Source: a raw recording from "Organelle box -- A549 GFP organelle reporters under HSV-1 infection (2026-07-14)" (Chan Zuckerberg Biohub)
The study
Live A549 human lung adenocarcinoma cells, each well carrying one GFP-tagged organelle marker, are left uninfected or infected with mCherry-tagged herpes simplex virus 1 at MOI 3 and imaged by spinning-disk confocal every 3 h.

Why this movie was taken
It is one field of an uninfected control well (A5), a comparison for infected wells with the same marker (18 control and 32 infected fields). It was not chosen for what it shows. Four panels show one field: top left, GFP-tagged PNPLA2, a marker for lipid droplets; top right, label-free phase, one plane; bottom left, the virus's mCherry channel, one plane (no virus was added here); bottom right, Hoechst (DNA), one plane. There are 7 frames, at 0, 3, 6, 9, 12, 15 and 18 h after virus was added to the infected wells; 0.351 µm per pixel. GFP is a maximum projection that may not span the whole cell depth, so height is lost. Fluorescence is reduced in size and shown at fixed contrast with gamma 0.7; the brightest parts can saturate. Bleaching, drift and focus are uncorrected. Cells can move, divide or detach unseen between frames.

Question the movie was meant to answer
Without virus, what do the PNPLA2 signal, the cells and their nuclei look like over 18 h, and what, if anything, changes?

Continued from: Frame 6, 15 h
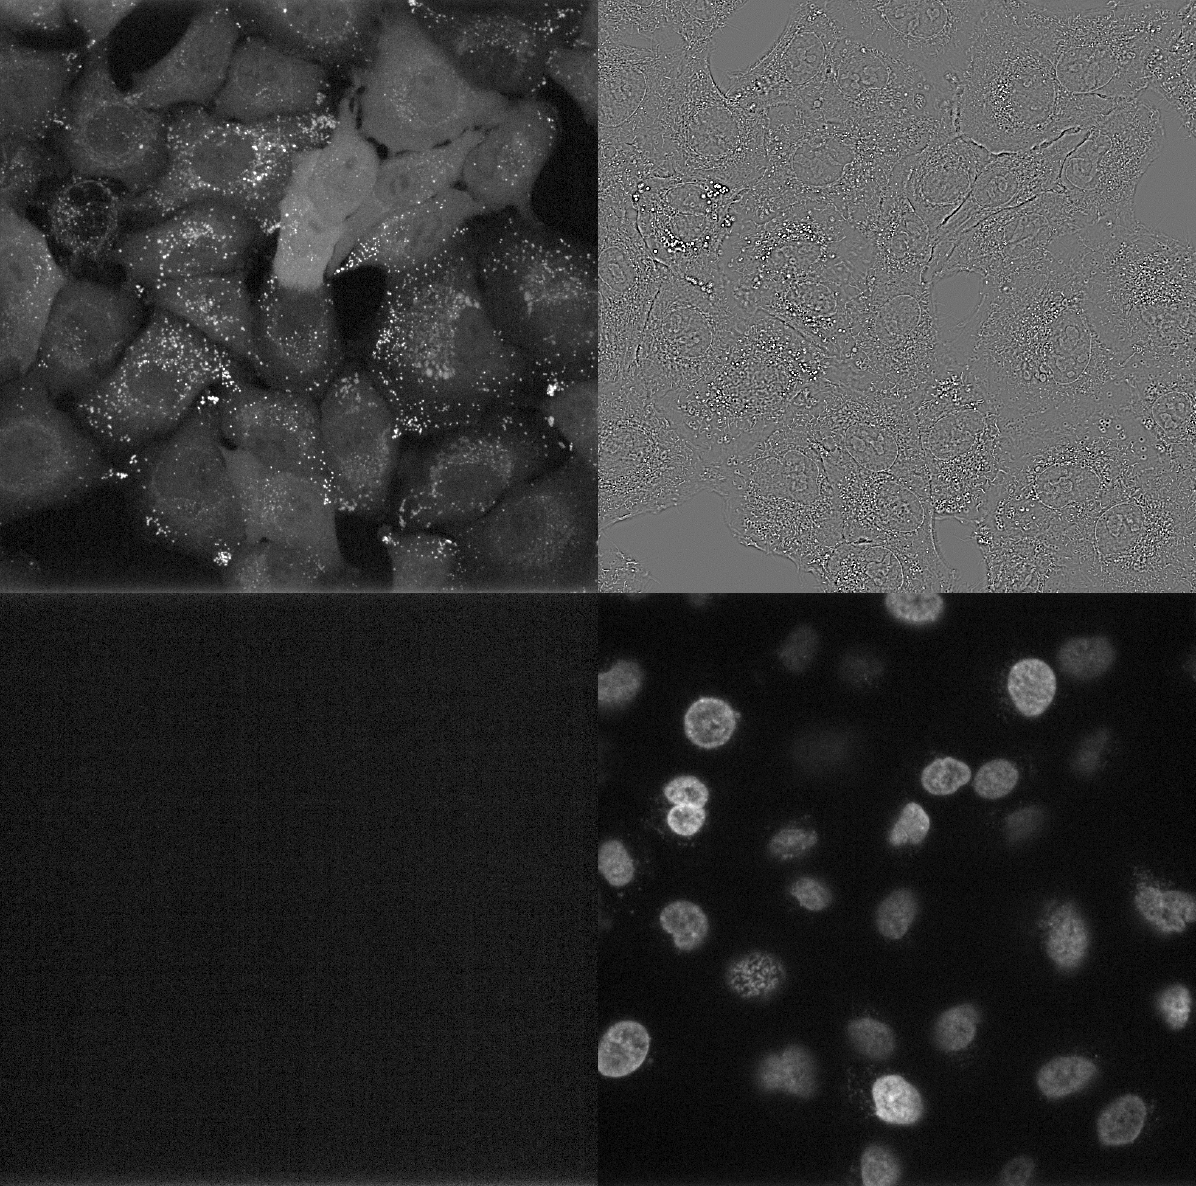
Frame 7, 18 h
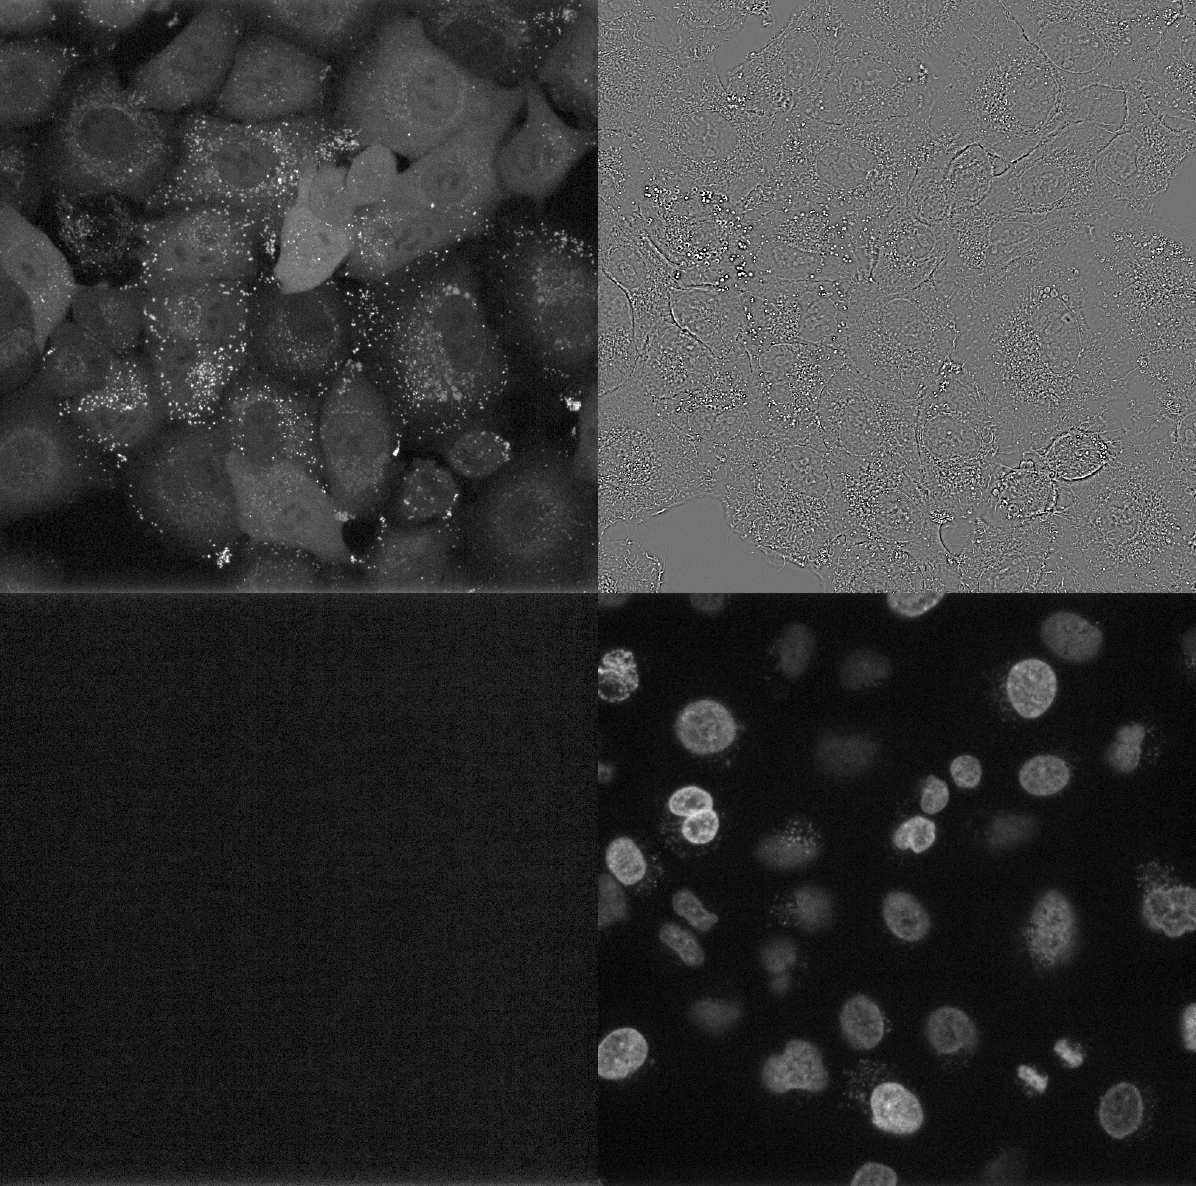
Without virus, the cells are still dividing, and one has now been caught separating its chromosomes. In the lower-right group, a spread cell has become two rounded, adjoining cells, each with a compact chromatin plate, as in late anaphase or telophase. PNPLA2 puncta are present in both, again showing inheritance of lipase-bearing structures.

The prophase cell has given way to two puncta-bearing cells with separate nuclei, supporting that staging. One nucleus has a small Hoechst body beside it, possibly a micronucleus from a missegregated chromosome. The notched nucleus to its upper left and one nucleus in the PNPLA2-bright group have each been replaced by two smaller ones, probably further divisions. At the upper-left edge, another nucleus has coarse, clumped chromatin resembling prophase, while its cell remains spread.

Neighbours have spread into the central gap, and cells now cover about 93% of the field, against 60% at 0 h. The granule-rich cell keeps its paired nuclei, and mCherry stays at background. Over 18 h, PNPLA2 puncta kept pace with cell number, at roughly 40 per visible nucleus, but dimmed: their summed signal per cell area fell by about 60% and the diffuse pool by about a third. Bleaching, thinner cells, less lipase or smaller droplets could each contribute.

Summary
These A549 cells store neutral fat in droplets, and PNPLA2 moves between cytosol and droplet surfaces to begin its breakdown. At 0 h, spread cells in loose islands carried PNPLA2 puncta over a diffuse pool that varied widely between neighbours. By 3 h the puncta had dimmed across the field without becoming fewer, and they stayed dimmer. From 3 to 9 h, cells crawled and reshaped. One elongated cell let go of a neighbour, dragged its long process behind it and then drew it in, probably by contraction and loss of adhesion. In another cell, puncta ringed the nucleus from 3 h on and briefly tightened into a thin line at 9 h. From 12 h, division became evident: two attached cells with crinkled nuclei replaced one cell, the formerly elongated cell reached prophase at 15 h and was replaced by two by 18 h, and another cell was caught with separated chromatin plates at 18 h. Puncta in both partners show that lipase-bearing structures pass to both daughters. By 18 h, spreading, division and probably immigration had raised cell cover from about 60% to 93% of the field. The tag shows where lipase is, so fat consumption remains unknown.

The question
Partly answered. Uninfected cells stay mostly attached, move, divide and crowd together, and no nucleus clearly fragments, although one compact Hoechst body at 3 h is unexplained. Visible nuclei rise from roughly 25 to 40, although immigration and focus contribute. About seven divisions are seen or likely, all after 9 h; one before 3 h cannot be excluded. PNPLA2 puncta stay near 40 per visible nucleus but dim: their summed signal per cell area falls by about 60%, a third of it lost in the first 3 h, while the diffuse pool falls by about a third over 18 h. Two other uninfected fields, one from another well, lose a similar share of puncta signal, so this is a baseline trend that infected wells must be compared with. Spot width does not change, so blur is unlikely; bleaching, thinner cells, lower expression, lipase release or smaller droplets could explain it. Nuclei are mainly smooth ovals, with persistent paired or lobed exceptions and mitotic figures at 15–18 h. mCherry stays at background. Three fields cannot define normal variation, and neither droplet volume nor lipolysis was measured.

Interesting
1. The granule-rich cell keeps paired nuclei without visibly dividing, and its coarse phase granules show little or no excess PNPLA2 over the cytoplasm beside them, whereas a neighbour's granules are almost three times brighter than their surroundings. It may be a binucleate, arrested cell with vacuoles, lipase-poor droplets or lamellar bodies, which A549 cells form in long culture (PMC5085087). The mismatch is fairly secure; arrest is a guess. Neutral-lipid dye, LAMP1, ABCA3 and p21 staining, with a membrane marker, would test this.

2. Hoechst specks lie outside many nuclei from 0 to 18 h, often clustered on one side, and do not visibly coincide with PNPLA2 puncta. They could be dye in lysosomes, mitochondrial DNA or mycoplasma. Their presence is clear, their identity unknown. Lysosome and mitochondrial markers, DNase treatment of fixed cells and mycoplasma PCR would separate these.

3. Bright PNPLA2 clumps sit at cell margins beside gaps, clearest from 9 to 18 h. One stayed within about 6 µm of its 9 h place through 18 h and loosened into separate puncta inside a thin cell margin, which favours droplets held at the edge over shed debris. I am moderately sure of the location and unsure of the cause. Faster imaging with membrane and neutral-lipid dyes would show whether clumps detach.

